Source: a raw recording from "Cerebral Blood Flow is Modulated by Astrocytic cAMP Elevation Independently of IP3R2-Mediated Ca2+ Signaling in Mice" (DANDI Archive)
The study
The authors ask whether a rise in astrocyte cAMP changes brain vessel diameter in mice, and whether that needs calcium release through IP3R2. bPAC, a bacterial enzyme that makes cAMP under blue light, is expressed in cortical astrocytes by AAV; control mice are compared.

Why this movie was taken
It is one of many recordings, from the comparison group for the bPAC mice; what the controls received instead is not stated. Male C57BL/6J, 11 weeks, awake; somatosensory cortex from above, one-photon macroscope. Left: fluorescence of Pink Flamindo in astrocytes (brighter when cAMP rises); vessels are dark, single cells unresolved. Right: smoothed change from the first 18 s, -12% (black) to +12% (white), mid-grey none. Blue light is on 18.9 to 19.9 s; the even flash then is light leaking into the camera. The clip runs 0 to 119.2 s, 150 frames about 0.8 s apart, each averaging 4 raw frames (231-830 of 1600). Blood volume, movement and bleaching also change brightness; motion and bleaching are uncorrected. Scale not recorded; the picture may be rotated or mirrored.

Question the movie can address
In an awake control mouse, does brightness of the cortex or vessels change around a 1 s blue-light pulse, and if so when and where?

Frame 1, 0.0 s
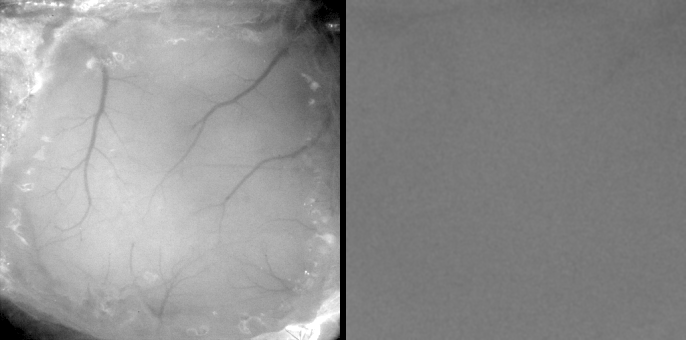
The cortex is at rest, about 19 s before the blue pulse, with astrocyte cAMP and blood supply near their baseline. Astrocytes fill the tissue between the vessels and wrap them with endfeet, and their Pink Flamindo gives the diffuse glow, with single cells blurred together. Surface vessels stand out as dark branching trees because they lack the sensor and their haemoglobin absorbs light; arteries and veins cannot be told apart reliably here.

In astrocytes, noradrenaline and other signals acting on Gs-coupled receptors can raise cAMP, while phosphodiesterases break it down. Vessel calibre is set by smooth muscle and pericytes, under the influence of neurons, endothelium and probably astrocytes. In the bPAC mice, blue light should make cAMP directly inside astrocytes. This comparison animal tests what the light, the awake state and spontaneous blood flow do without that drive, presumably because its astrocytes lack bPAC.

The change map is even and close to no change, with the tissue about 0.6% below the baseline average and the upper right corner, near the window edge, nearly 2% below it. No local cAMP rise or strong vessel response is under way. A very faint darker streak along the large upper right vessel probably means slightly more blood there than in the baseline average.

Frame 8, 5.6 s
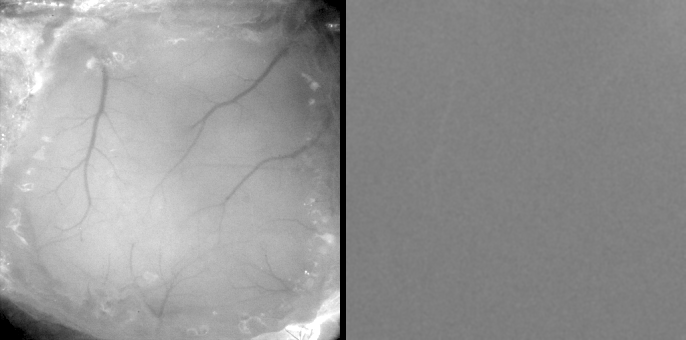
The cortex stays at rest until about 4.8 s, then the blood in its large vessels probably starts to fall, with no blue light yet. The tissue brightens by roughly 0.7% within one 0.8 s frame, more in the upper window and by over 2% in the upper right corner, while the left trunk gains a faint bright line because it brightens more than the tissue beside it. A fluctuation in excitation light would lift vessel and tissue by the same percentage and leave no line, and the brain barely shifts sideways. Less haemoglobin along the trunk, or better oxygenated blood, fits best; the corner may also move slightly.

Astrocytes probably did not raise cAMP together this fast: in awake mice, astrocyte Pink Flamindo takes tens of seconds to peak even during long noradrenaline release (PMC6981284). The dark streak along the upper right vessel has faded too. Shifts of about 1% therefore occur without stimulation, which sets a floor for judging any response to the pulse.

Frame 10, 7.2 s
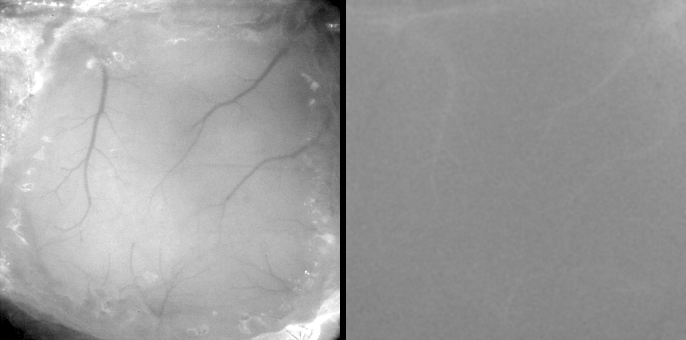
The cortex now probably holds less blood, as part of a spontaneous fluctuation about 12 s before the blue pulse. The left trunk leads, and by 6.4 s both right-hand trunks follow; by 7.2 s a lower branch and the upper rim also stand out, while the tissue rises by roughly another 1% from 5.6 s. The trunks absorb about 10% less light than at 4 s, yet none becomes broader. Defocus strong enough to make them this pale would broaden them by about a tenth, so less haemoglobin along them, or better oxygenated blood, explains the bands better. No narrowing is measurable.

Behaviour is not recorded, so the trigger is a guess. In other awake mice, starting to run makes an inert fluorescent protein brighten by about 1% as surface vessels contract (PMC12119086), and haemoglobin falls first in the large draining veins (PMC11931294). Arousal could act in this way here. Noradrenaline released with arousal can also raise astrocyte cAMP, but 3 to 5 s of release did not raise it significantly in other work (PMC6981284), so the sensor probably adds little.

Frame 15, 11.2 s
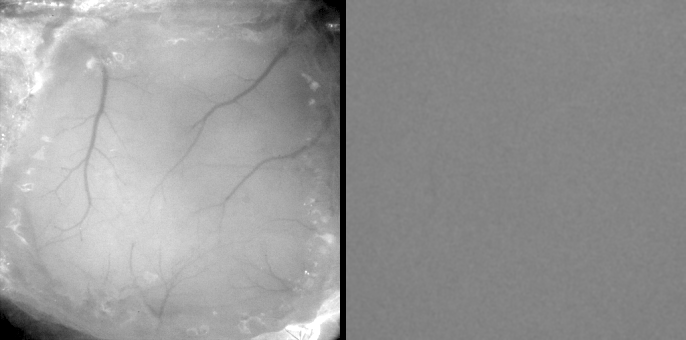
The cortex is probably refilling with blood as the spontaneous dip ends, about 8 s before the blue pulse. The left trunk recovers first, losing most of its bright band by 8.0 s and absorbing fully again by 11.2 s; the right-hand trunks fade more slowly, with a trace on the upper one to the end. The tissue dips, peaks again at 8.8 s, then falls by about 0.7% and ends half a percent above the baseline average.

A rise and recovery within about 6 s fits a brief change in vessel tone, as smooth muscle contracts and relaxes, or a surge of better oxygenated blood. Astrocyte cAMP usually outlasts its trigger by tens of seconds (PMC6981284), so this recovery weakens the idea that the sensor contributed much. The window rim and upper right corner brightened and faded too, so slight movement there may have added to the change, but no trunk changes width.

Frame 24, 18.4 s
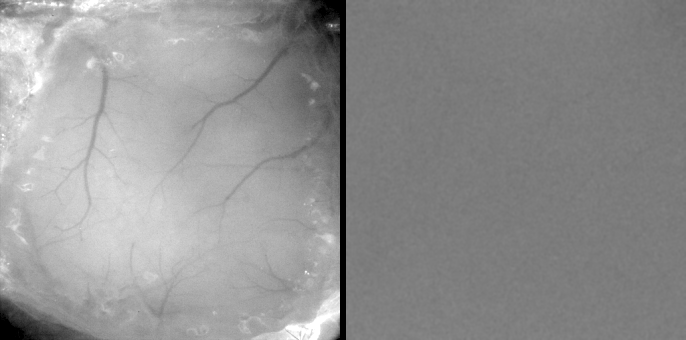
The cortex settles back to rest in the last seconds before the blue pulse. The tissue loses about half a percent by 12.0 s, then stays almost flat and ends barely below the baseline average. At 12.0 and 12.8 s the left trunk carries a faint dark line, and all three trunks absorb 2 to 4% more light at 12.8 s than they do once settled; the line is mostly gone by 13.6 s. The brain does not shift sideways with it, so a slight refilling overshoot after the earlier dip is the likeliest reading.

From about 12.8 s the upper right corner, near the window edge, is about half a percent darker than the rest, without following a vessel. Slow movement or uneven illumination explains this as well as a local blood-volume increase, and a fall in astrocyte cAMP has no specific support.

The pulse will therefore arrive in a quiet cortex with no visible vessel response. The tissue was about 0.8% below the baseline average in the first seconds and at the average now, so a dimming of less than 1% afterwards would mean little.

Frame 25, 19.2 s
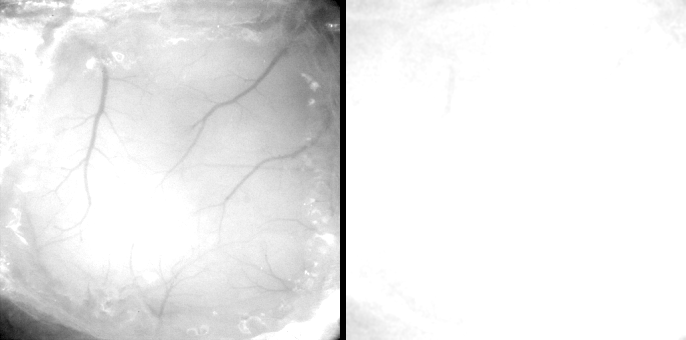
The cortex is now receiving the blue pulse, but its own response cannot be read. In bPAC mice this light would start cAMP synthesis inside astrocytes; here that drive is presumably absent. The whole window brightens within one frame and the change map passes its +12% limit almost everywhere, far too fast and widespread for astrocyte cAMP, so leaked light accounts for most of it.

Blood still shapes the flash: the upper part of the left trunk and parts of the upper right vessel rise less than the surrounding tissue. A plain added offset would raise dark vessels most in percentage terms, so some of this light has probably passed through tissue, where haemoglobin absorbs blue strongly. This is not evidence of dilation, and no trunk visibly changes width.

Blue light can also photoswitch some red sensors built on mApple, as Pink Flamindo is, so brightness persisting after the pulse would not by itself prove a cAMP rise.

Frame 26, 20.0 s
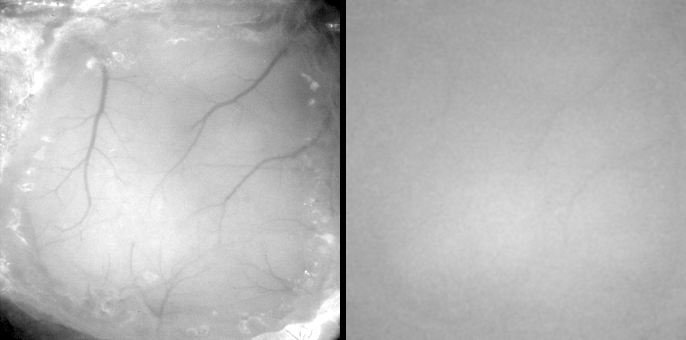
The cortex is still lit by the end of the blue pulse in this 0.8 s average, so its 4 to 8% brightening is mostly leaked light rather than astrocyte cAMP. The excess, roughly 4% in the upper window and 7 to 8% in the lower centre, is about two fifths of the previous flash and has nearly the same pattern, as expected if a 1 s pulse straddles the two averages. Some of it may be Pink Flamindo photoswitched by the light: in a related mApple-based sensor, blue light raises fluorescence for about a second (PMC3586699).

The two right-hand trunks, and faintly the left trunk, rise less than the tissue around them. Haemoglobin shielding the light beneath explains this without dilation, and no trunk widens measurably. In other work, blue light alone has dilated cortical arterioles in mice lacking opsins, above about 0.5 mJ (PMC5290324); the energy here is not stated, so a later vessel response remains possible.

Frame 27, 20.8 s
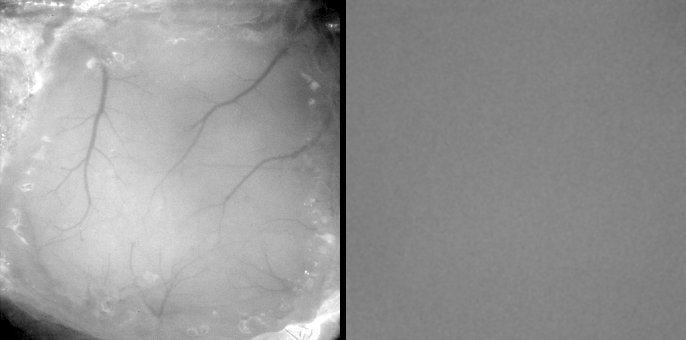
Astrocytes across the cortex show no lasting cAMP rise in this first second after the blue light. The excess of 4 to 8% collapses to within about 1% of baseline in a single 0.8 s step, as leaked light does when the pulse ends. In a bPAC mouse from the same study, Pink Flamindo instead stayed about 15% high for many seconds.

The small remainder keeps the pattern of the flash: the lower centre is still about 1% brighter than just before the pulse and the upper window about half a percent. Spontaneous shifts before the pulse had the opposite pattern, strongest in the upper window. Photoswitched sensor relaxing within about a second would leave this, as in a related mApple-based sensor (PMC3586699), though a lingering glow from the optics would look the same.

The vessels also merge back into an even change map and keep their width. Their weaker rise during the glow therefore reflected haemoglobin absorbing light rather than dilation. A slower vascular response, which typically develops over seconds, could still follow.

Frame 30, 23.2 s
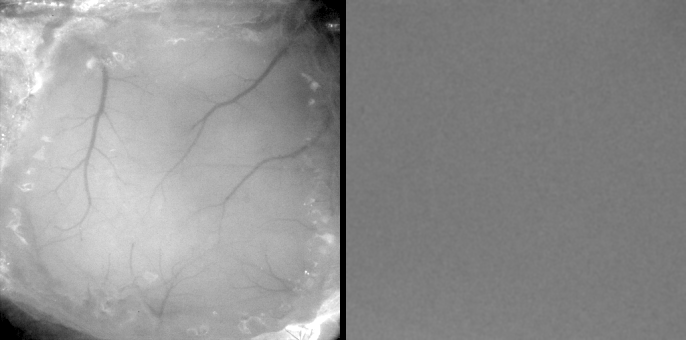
The cortex returns to its resting level and then drifts barely below it, so about 3 s after the blue light there is still no sign of astrocytes accumulating cAMP. Pink Flamindo would brighten if they did, but the remaining excess of under 1% is mostly gone by 21.6 s, and the tissue then slides to roughly half a percent below baseline by 23.2 s. The steep first step followed by this faster-fading remainder fits a small photoswitched fraction relaxing.

A slight rise in blood volume could produce the late dimming, since haemoglobin absorbs the light. In sensory-evoked responses arterioles often begin dilating within about a second, but here the dimming is nearly even across the window, no trunk absorbs more light, and none widens. The tissue was as dim as this in the first seconds of the recording, so an ordinary fluctuation is enough to explain it, and a vascular response is not established.

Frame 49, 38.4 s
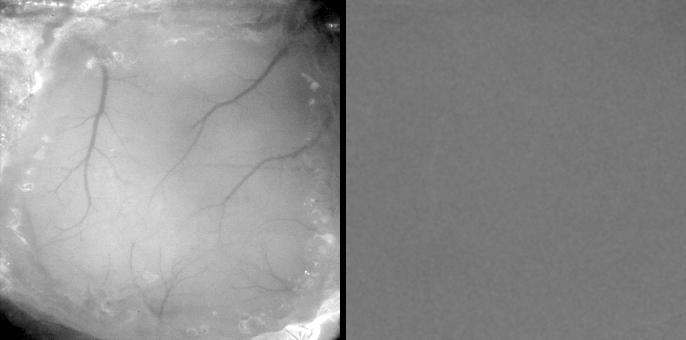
The cortex makes one brief vascular fluctuation 4 to 6 s after the blue light and otherwise stays near rest, while its astrocytes give no sign of a delayed cAMP rise. At 24.0 s the left trunk brightens clearly, absorbing about 6% less light than in the quiet period before the pulse, and the right-hand trunks follow faintly. The tissue peaks at 24.8 s, about 0.7% above its level at 23.2 s, and by 25.6 s the left trunk carries a dark line, absorbing about 3% more. Less blood and then a refilling overshoot would give this sequence, as in the episode before the pulse. Its timing alone does not tie it to the light: another 1 s pulse recording from this mouse shows no comparable change then, and no trunk widens.

Dark lines return weakly along the left trunk at 28.0 and 35.2 s, and by 38.4 s its lower part is faintly bright, so this vessel keeps fluctuating. A cAMP response building over seconds should have brightened Pink Flamindo by now, but the tissue sinks to 0.5 to 1% below baseline, the same level as at the start of the recording. That return needs no bleaching or fall in cAMP.

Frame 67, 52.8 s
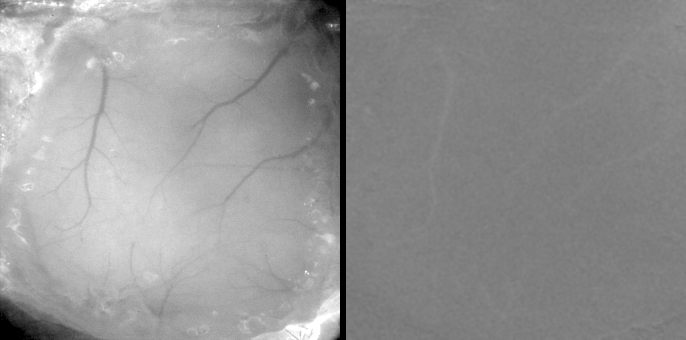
The cortex is probably entering another spontaneous dip in blood volume, about 33 s after the blue light. The left trunk brightens clearly at 52.0 s and all three trunks are bright at 52.8 s, absorbing about 8% less light than before the pulse, while the tissue rises by roughly 1% from its low at 50.4 s, back to baseline. Less haemoglobin along the trunks, or better oxygenated blood, would let more fluorescence through. This is the pattern seen before the pulse at 7.2 s, so the vessels produce it without blue light and its lateness gives no reason to link it to the pulse.

Weaker versions came and went on the way: along all three trunks at 40.8 and 44.8 s, with a dark line on the left trunk at 46.4 s as the second one ended, and mainly the left trunk at 48.0 s. Vessel tone therefore probably wavers continually. The upper right corner brightens too, so slight movement there is possible, but the trunks grow paler without growing broader, which argues against defocus. Astrocyte cAMP usually rises too slowly for this step.

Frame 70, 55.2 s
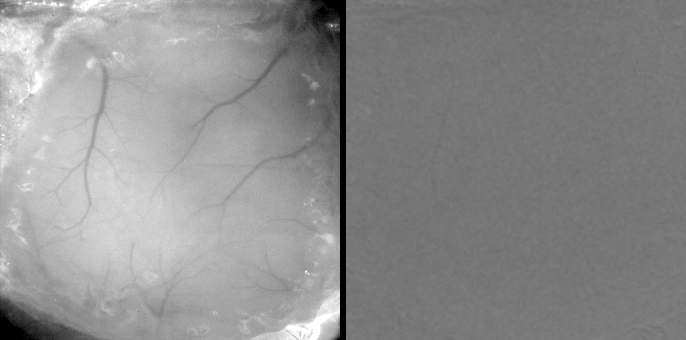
The cortex comes out of its brief dip in blood volume within about 2.5 s. The tissue peaks half a percent above baseline at 53.6 s, when the left trunk is already losing its bright band while the right-hand trunks keep theirs. The map is nearly even by 54.4 s, and by 55.2 s the tissue sits roughly 1% below baseline, with a thin dark line along the left trunk. Refilling with a slight overshoot would produce this, as after the first episode, if vascular smooth muscle relaxed. The left trunk again changes about one frame ahead of the others.

Fine surface branches lose and regain contrast in step with the trunks, so they look crisper at 55.2 s than at 52.8 s. Movement along the line of sight could do that, but defocus would broaden the trunks and lessen fine branches more than large ones, and neither is clear. The brain hardly shifts sideways. A change in absorbing blood therefore remains the better reading, although no narrowing is measurable. Astrocyte cAMP is an unlikely cause, since its clearance should be slower.

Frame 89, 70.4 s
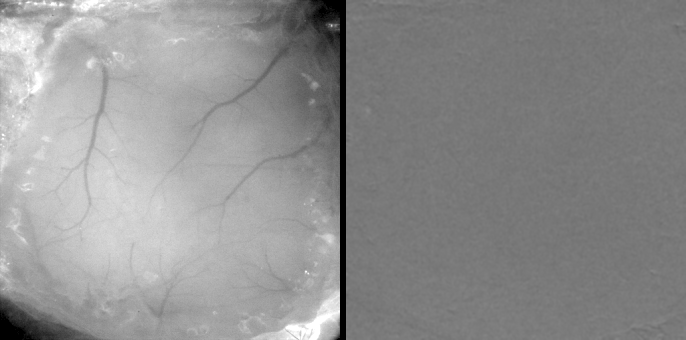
The cortex makes two more short spontaneous fluctuations and is back near rest by 70.4 s, about 50 s after the blue light. The left trunk brightens at 58.4 to 59.2 s, with the others fainter, and all three trunks brighten together at 61.6 s, when they absorb 7 to 8% less light than before the pulse. The tissue reaches baseline with each and falls back to about 0.7% below it in between. Brief losses of absorbing blood fit both, since the trunks do not broaden. The second lasts barely a second, faster than astrocyte cAMP is expected to rise and clear.

At 65.6 s the bands are gone, and a thin dark line follows a bend of the upper right-hand trunk, as a slow sideways creep of the brain would leave. Weak bands return between 67 and 70 s, mainly on the left trunk. The tissue ends about 0.7% below baseline, the level it had in the first seconds of the recording. Astrocytes therefore show no sustained cAMP rise and the vessels no sustained change; the dark line along the left trunk at 55.2 s is gone by 56.0 s, so it was not the start of a lasting dilation.

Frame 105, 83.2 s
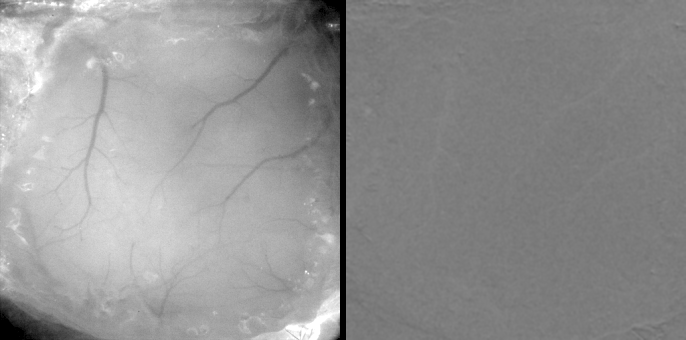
The cortex passes through more weak spontaneous fluctuations, probably in blood volume, more than a minute after the blue light. Bright bands appear along all three trunks at 76.8 to 77.6 s, fade by 78.4 s, flicker at 79.2 s and return at 82.4 to 83.2 s, when the trunks absorb 5 to 9% less light than before the pulse. The tissue rises by about half a percent with the first and again from 80.8 to 83.2 s, ending about 0.3% below baseline. Less haemoglobin along the trunks, as smooth muscle tone wavers, or better oxygenated blood would let more fluorescence through. The trunks become paler without becoming broader, which fits defocus poorly, and no narrowing is measurable.

These bands are single and follow much of each trunk, so sideways displacement explains them poorly. Similar brightening occurred before the pulse and near 52.8 s, so nothing ties this one to the light. Astrocytes still show no sustained cAMP rise: Pink Flamindo brightness stays within its spontaneous range.

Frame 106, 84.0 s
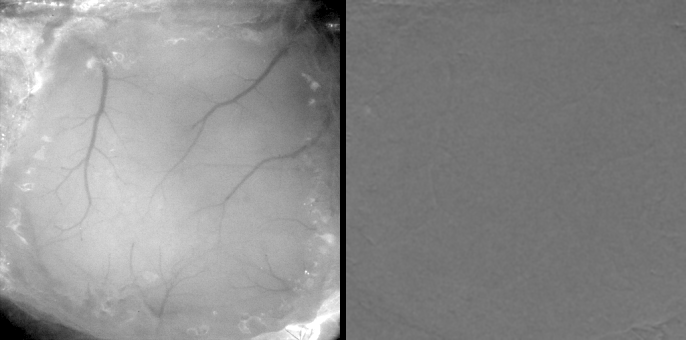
The cortex drops out of the weak fluctuation within one 0.8 s step, probably as blood refills its vessels. The tissue falls by roughly 1%, fairly evenly across the window, to a little over 1% below baseline, and the bright bands along the three trunks vanish apart from thin traces. All three trunks regain nearly their full absorption, 4 to 7% more than at 83.2 s.

Fine surface branches also look somewhat crisper than at 83.2 s, but the trunks do not become narrower, as they would if the brain had moved back into focus, and the brain hardly moves sideways in this step. More haemoglobin would darken trunks, branches and tissue together, so vessel tone remains the better reading. No trunk visibly widens.

Astrocyte cAMP is an unlikely cause, because phosphodiesterases would not normally clear it this fast or this uniformly. The fall comes about 64 s after the blue light and matches earlier spontaneous shifts in size, so nothing ties it to the pulse.

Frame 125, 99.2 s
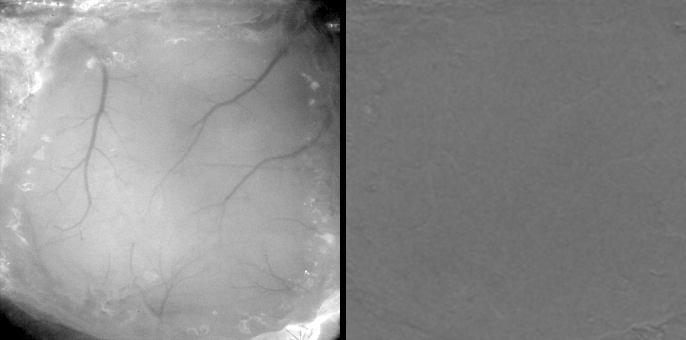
The cortex keeps fluctuating weakly through 99.2 s, about 79 s after the blue light, with astrocytes showing no late cAMP rise and vessels no sustained change. The tissue steps down to about 1.5% below baseline at 86.4 s and then stays between 1.1 and 1.6% below it. Bleaching should dim the sensor smoothly, so a step like this points to something faster, such as slightly more blood in the tissue, with bleaching perhaps beneath it.

All three trunks brighten briefly at 84.8, 91.2 and 97.6 s, each time with the left trunk strongest; at 91.2 s it absorbs about 8% less light than before the pulse. The tissue rises only slightly with them, by up to about 0.4%. The trunks do not broaden, so a waver in the blood they carry fits better than defocus, and no narrowing is measurable. The thin traces left along parts of the trunks at 99.2 s may include small residual displacement, because the brain has crept slowly sideways since the start.

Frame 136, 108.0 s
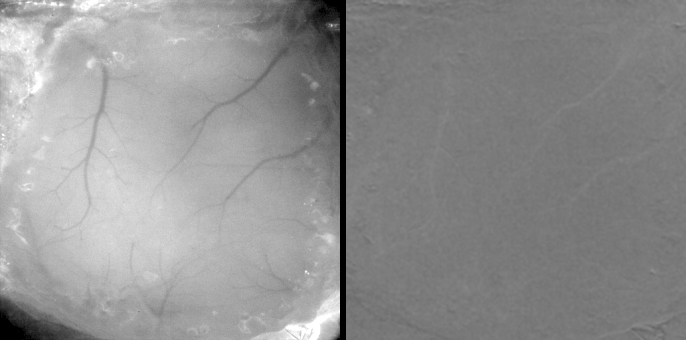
The cortex enters a stronger spontaneous fluctuation, probably in blood volume, about 88 s after the blue light. Until 106 s the tissue holds roughly 1 to 1.7% below baseline, while faint bands flicker along all three trunks, at 100.8 to 101.6 s and at 104.0 to 104.8 s. They then strengthen to a peak at 107.2 to 108.0 s, with the trunks absorbing 7 to 11% less light than before the pulse, and the tissue rises by roughly 1%, to half a percent below baseline. Less haemoglobin, if smooth muscle tone rose, would brighten trunks and tissue together, and the trunks do not broaden as defocus would make them. Bright spots at the window edge have lost some contrast, so a slow change in position or focus may add a little.

Recurring fluctuations on a slightly lowered background explain this without astrocytes. They give no sign of a late cAMP rise, although a small arousal-driven contribution to this step cannot be excluded.

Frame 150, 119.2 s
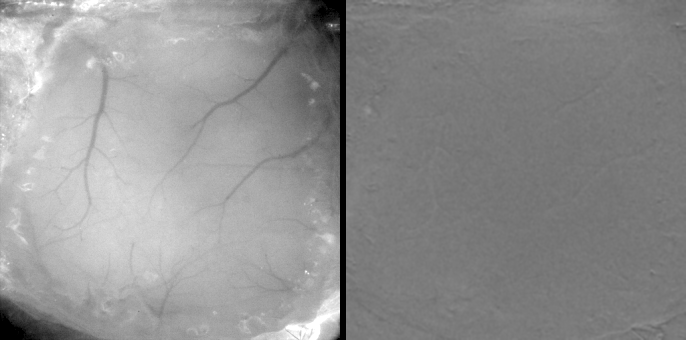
The cortex passes through its strongest fluctuation of the recording and ends near rest, about 99 s after the blue light. The trunk bands ease at 109.6 s while the upper right corner jumps by about 3%, then build from 110.4 s to a peak at 112.8 s, when the left trunk absorbs about 15% less light than before the pulse and the right-hand trunks about 10% less. They have largely gone by 115.2 s, and a weaker set follows at 116.8 s. A loss of blood from the trunks could do this, but here the brain also shifts slightly sideways, the corner brightens and bright edge spots lose contrast, so movement or tilt contributes. The left trunk looks about 3% narrower from 109.6 s, yet stays so at 115.2 s after its absorption recovers, so this is not good evidence of constriction. The thin dark line left on a bend of the upper right-hand vessel fits displacement too.

The tissue ends about 0.7% below baseline, as in the first seconds of the recording and brighter than around 90 to 105 s, so no net bleaching is evident. Across the recording, this control therefore shows a brief light artefact but no sustained astrocyte cAMP rise or vessel response tied to the pulse; small responses could hide within the spontaneous changes of about 1%.

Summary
Cortical astrocytes surround the vessels with endfeet, and their Pink Flamindo would brighten if cAMP rose. Haemoglobin absorbs light, so blood volume and oxygenation also alter the signal, while smooth muscle sets vessel calibre. The cortex began near rest, brightened by about 2% between 4.8 and 7.2 s as the large trunks absorbed about 10% less light, and recovered by 12 s with a slight overshoot. It was quiet at 18.4 s.

During the pulse (19.2 s) nearly the whole window exceeded +12%. It was 4 to 8% high at 20.0 s, mostly leaked light from the end of the pulse, and within about 1% of baseline at 20.8 s, when a faint remainder kept the flash pattern, as briefly photoswitched sensor would. A small trunk fluctuation came at 24.0 to 25.6 s. Similar ones recurred, mainly near 52.8, 61.6, 77, 83, 91.2, 107 and 112.8 s. The trunks paled without broadening, so wavering blood content explains most of them better than focus; movement also contributed at 109.6 to 113.6 s. The tissue ended about 0.7% below baseline, its level at the start, so no net bleaching is evident. No astrocyte cAMP rise or vessel calibre change was established.

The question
The movie answers partly. Brightness certainly changes with the pulse: across the whole window at 19.2 and 20.0 s, mostly gone by 20.8 s. Leaked light, plus a small and brief photoswitching-like remainder, explains this better than cAMP. Afterwards there is no sustained brightening or vessel widening, whereas a bPAC mouse from the same study brightened by about 15% and took more than a minute to recover. The trunk fluctuation 4 to 6 s after the pulse resembles the one before it and those long after, and another recording from this mouse lacks it, so it cannot be tied to light. Responses below about 1%, responses during the flash and small calibre changes could be missed. A few controls cannot exclude a light effect generally.

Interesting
1. The three large trunks repeatedly paled together, before and long after the pulse, by 5 to 15%, while the tissue usually brightened by up to about 1%. Arousal-linked changes in vessel tone or oxygenation could cause this; in a recording from the same mouse under ketamine-xylazine, vessel contrast fluctuated several times less. Confidence is high that it recurs, moderate that blood causes most of it, low on the trigger. Record pupil, running and haemoglobin absorption, with a cAMP-insensitive red protein.

2. The left trunk often changed first, by up to one frame (5.6, 24.0, 52.0 and 58.4 s), and recovered first. It may be an upstream artery, a vein that responds early to running, or a place where the brain moves more. Confidence is moderate for the lead, low on cause. Identify arteries by flow direction or a smooth-muscle label, and measure diameter with two-photon imaging.

3. The trunks rose less than tissue during the light (19.2 and 20.0 s), so blood may shield nearby astrocytes and, in bPAC mice, make cAMP production uneven. Confidence is moderate for absorption, low for its consequence. Map blue light with excitation off and in sensor-free mice, which would also test the brief remainder at 20.8 s, then compare cAMP beneath and between vessels.

